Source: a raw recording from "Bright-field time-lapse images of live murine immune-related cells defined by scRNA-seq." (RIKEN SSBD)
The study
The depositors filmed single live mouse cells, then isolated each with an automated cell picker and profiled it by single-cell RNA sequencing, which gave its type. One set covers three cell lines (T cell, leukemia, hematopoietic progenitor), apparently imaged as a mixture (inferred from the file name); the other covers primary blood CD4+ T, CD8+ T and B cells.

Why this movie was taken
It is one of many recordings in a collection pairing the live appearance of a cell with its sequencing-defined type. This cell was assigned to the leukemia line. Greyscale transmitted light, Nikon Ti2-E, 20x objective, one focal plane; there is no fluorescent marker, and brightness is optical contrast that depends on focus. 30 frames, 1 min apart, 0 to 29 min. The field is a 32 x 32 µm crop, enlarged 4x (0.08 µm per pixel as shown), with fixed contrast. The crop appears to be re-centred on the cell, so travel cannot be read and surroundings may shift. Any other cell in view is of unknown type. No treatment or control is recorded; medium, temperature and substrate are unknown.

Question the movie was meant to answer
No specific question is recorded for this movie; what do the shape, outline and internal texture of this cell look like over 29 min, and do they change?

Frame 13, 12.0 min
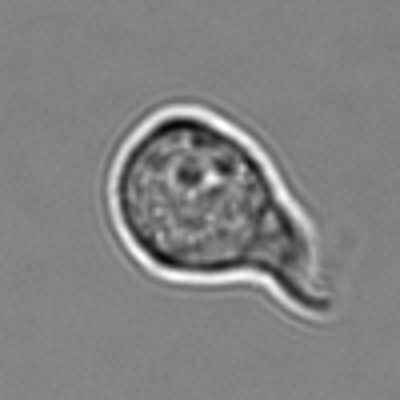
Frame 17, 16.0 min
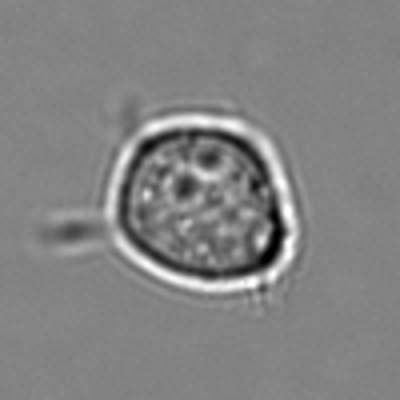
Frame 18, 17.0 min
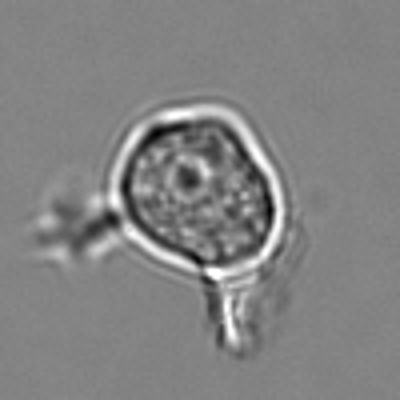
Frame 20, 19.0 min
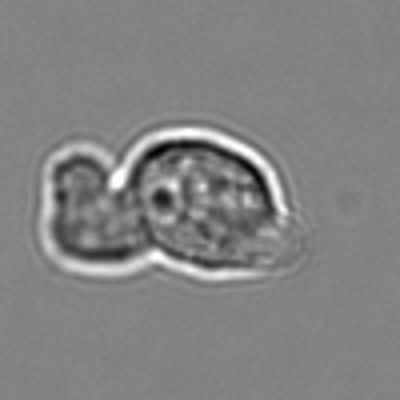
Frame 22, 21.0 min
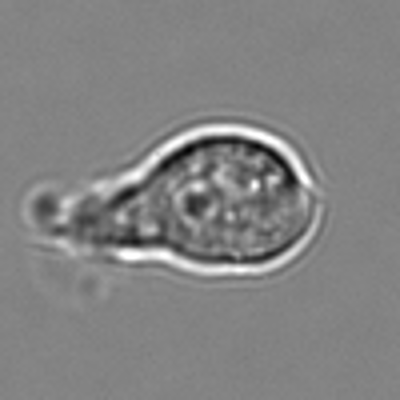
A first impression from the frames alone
Two inner dark bodies turn steadily as a pair, as if the nucleus rotates against the cell outline. Seen: at 12 to 16 min the line from the larger ringed body to its partner swings the same way in every frame. Rough eye estimates from the close-ups are 12, 17, 25, 42 and 53 degrees. The spacing stays near 3 to 3.5 µm, and at 12 to 13 min a refractile granule lies between them. At 24 min a similar dark-bright-dark row is turned to about 90 degrees, but identity across the gap is not secure. The protrusion stays on one side of the cell at 12 to 16 min, so the whole outline does not appear to turn with the pair. Known: nuclei can rotate when microtubule motors or actin flow apply torque, and nucleoli then move together. Inference: a rotating nucleus with two nucleoli would explain a conserved pair better than freely moving vacuoles. The notes saw only a slight turn.

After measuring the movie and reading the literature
Two dark spots turn; nuclear rotation not shown
In one mouse leukemia cell the line joining two dark internal spots turned about 36 degrees in four minutes, but their spacing changed and in three of the four steps the surrounding texture turned less than they did, so the movie does not show the nucleus rotating, though it cannot rule it out.

Two tests the nuclear-rotation claim needs cannot be run here: a marker for the nucleus and a view in depth. What follows concerns one event in one cell.

The turn is real. The line joining the two dark bodies moves from 14 to 50 degrees between 12 and 16 min, in the same sense in four of four steps. Their spacing is not steady: it rises from 3.0 to 3.9 µm and returns. A rigid pair could do this only by tilting in depth, which a single-plane projection would hide.

A nucleus turning in the image plane should carry its texture with it. Patch matching, which recovers imposed turns of 5 to 15 degrees, shows the texture turning less than the pair in three of four steps, 4.5 against 25.7 degrees in total. Between 13 and 15 min the texture turns 2 to 4 degrees and the pair 20, under all six settings. Texture closest to the bodies also turns little, 5 degrees.

Several results go the other way. In the first step the texture fit gives 16 degrees, more than the pair, though the fit is poor and a mirrored-frame null scores nearly as well. From 12 to 14 min the pair's turn explains slightly more patches than the bulk fit (33 against 30). From 13 to 14 min the ringed body, not its partner, departs more from the bulk. The partner's large departure is mainly one step, and about 30% of texture patches depart as far. I therefore do not claim that the partner slides independently; the interior as a whole is not rigid, or is imperfectly matched.

Such turning is not rare among dark spots. An automatic search found one-sense turns of at least 30 degrees in 1 of 8 pair windows here, this event, and in 14 of 140 overlapping windows in another leukemia cell. There a followed pair turned the opposite way as the outline turned. The other four movies offered one pair window in total and are uninformative.

My best guess, at about 0.5, is unequal displacement of two bodies in a deforming cell; rolling in depth is the main rival. The cause and the identity of the bodies are untested. Re-centring of the crop cannot rotate the picture (inference).

The nearest paper I opened measures true nuclear rotation by the line between two nucleoli in Caco-2 cells, about 50 degrees per hour with the cytoplasm turning too. Bodies moving inside amoeboid cells are known. The record is silent, and no associated paper was found. Nothing new is established.

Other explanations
1. Roll or tilt in depth of cell or nucleus: about 0.27. For: spacing 3.0-3.9 µm fits a rigid rod tilted by about 39 degrees (inference, cos = 3.02/3.91); B fades at 17 min; sister pair turns with its outline. Against: 14->15 texture fits an in-plane rigid shift, 105/126 inliers. Test cannot be run without a z-stack.
2. In-plane nuclear rotation with two nucleoli: about 0.13. For: one-sense turn; first step compatible; texture in focus may be cytoplasm over a nucleus. Against: spacing not constant; texture near the bodies does not follow in 14->15 (0.0 degrees) or 14->16 (5.1); A stays near the bulk in 14->16, putting the axis near A. Test cannot be run without a marker.
3. In-plane turning of the whole cell as sole cause: about 0.07. Texture turns sum to about 20 of 36 degrees, mostly from one weak step; outline axis unusable because of protrusions.
4. Measurement artefact making the turn: about 0.03. The single-plane projection could make the spacing change and part of the turn (rival 1). Re-centring of the crop shifts but does not rotate the picture. Bicubic enlargement adds smoothness but not a 36 degree turn; no averaging was done.

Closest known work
Nearest: PMC12387757 (passages opened): isolated Caco-2 cells in DIC, nuclear rotation tracked by the line joining two nucleoli, about 50 degrees/hr, clockwise, more than 8 h, cytoplasm texture rotating too. Same: the measure. Differs: spread epithelial cells (migrating ones excluded); here about 9 degrees/min for 4 min, roughly ten times faster, with texture turning less in 3 of 4 steps. Left as new: nothing established, only one unexplained event.
PMC5155589 (passages opened): vesicles and granules in Acanthamoeba move superdiffusively, partly through cell locomotion. Same: bodies moved inside an amoeboid cell. Differs: protist, high-speed imaging.
PMC6679011 (passages opened): nucleoli seen label-free by refractive index in HeLa; no motion result.
PMC9630563 (not opened; abstract): macropinosomes in immune cells; a possible identity only.

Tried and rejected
My first draft said most of the turn came from B sliding; withdrawn, because texture turns sum to about 20 of 36 degrees over four steps and B's deviation is not unusual among patches. Outline axis: rejected, protrusions stay in the mask. Whole-disc correlation: turns of 6, 0, 15, 3 degrees (6, 0, 6, 0 without the pair), but alternatives score 0.4-0.6; support only. Mirrored-frame null still gives 14-35 inliers, so 12->13 and 13->14 are weak and 14->15 and 15->16 strong. 13->17 matching: control fails at 37 degrees. Sister-cell cumulative bulk turn: too noisy (one +11.5 step, 31/126 inliers), not used.

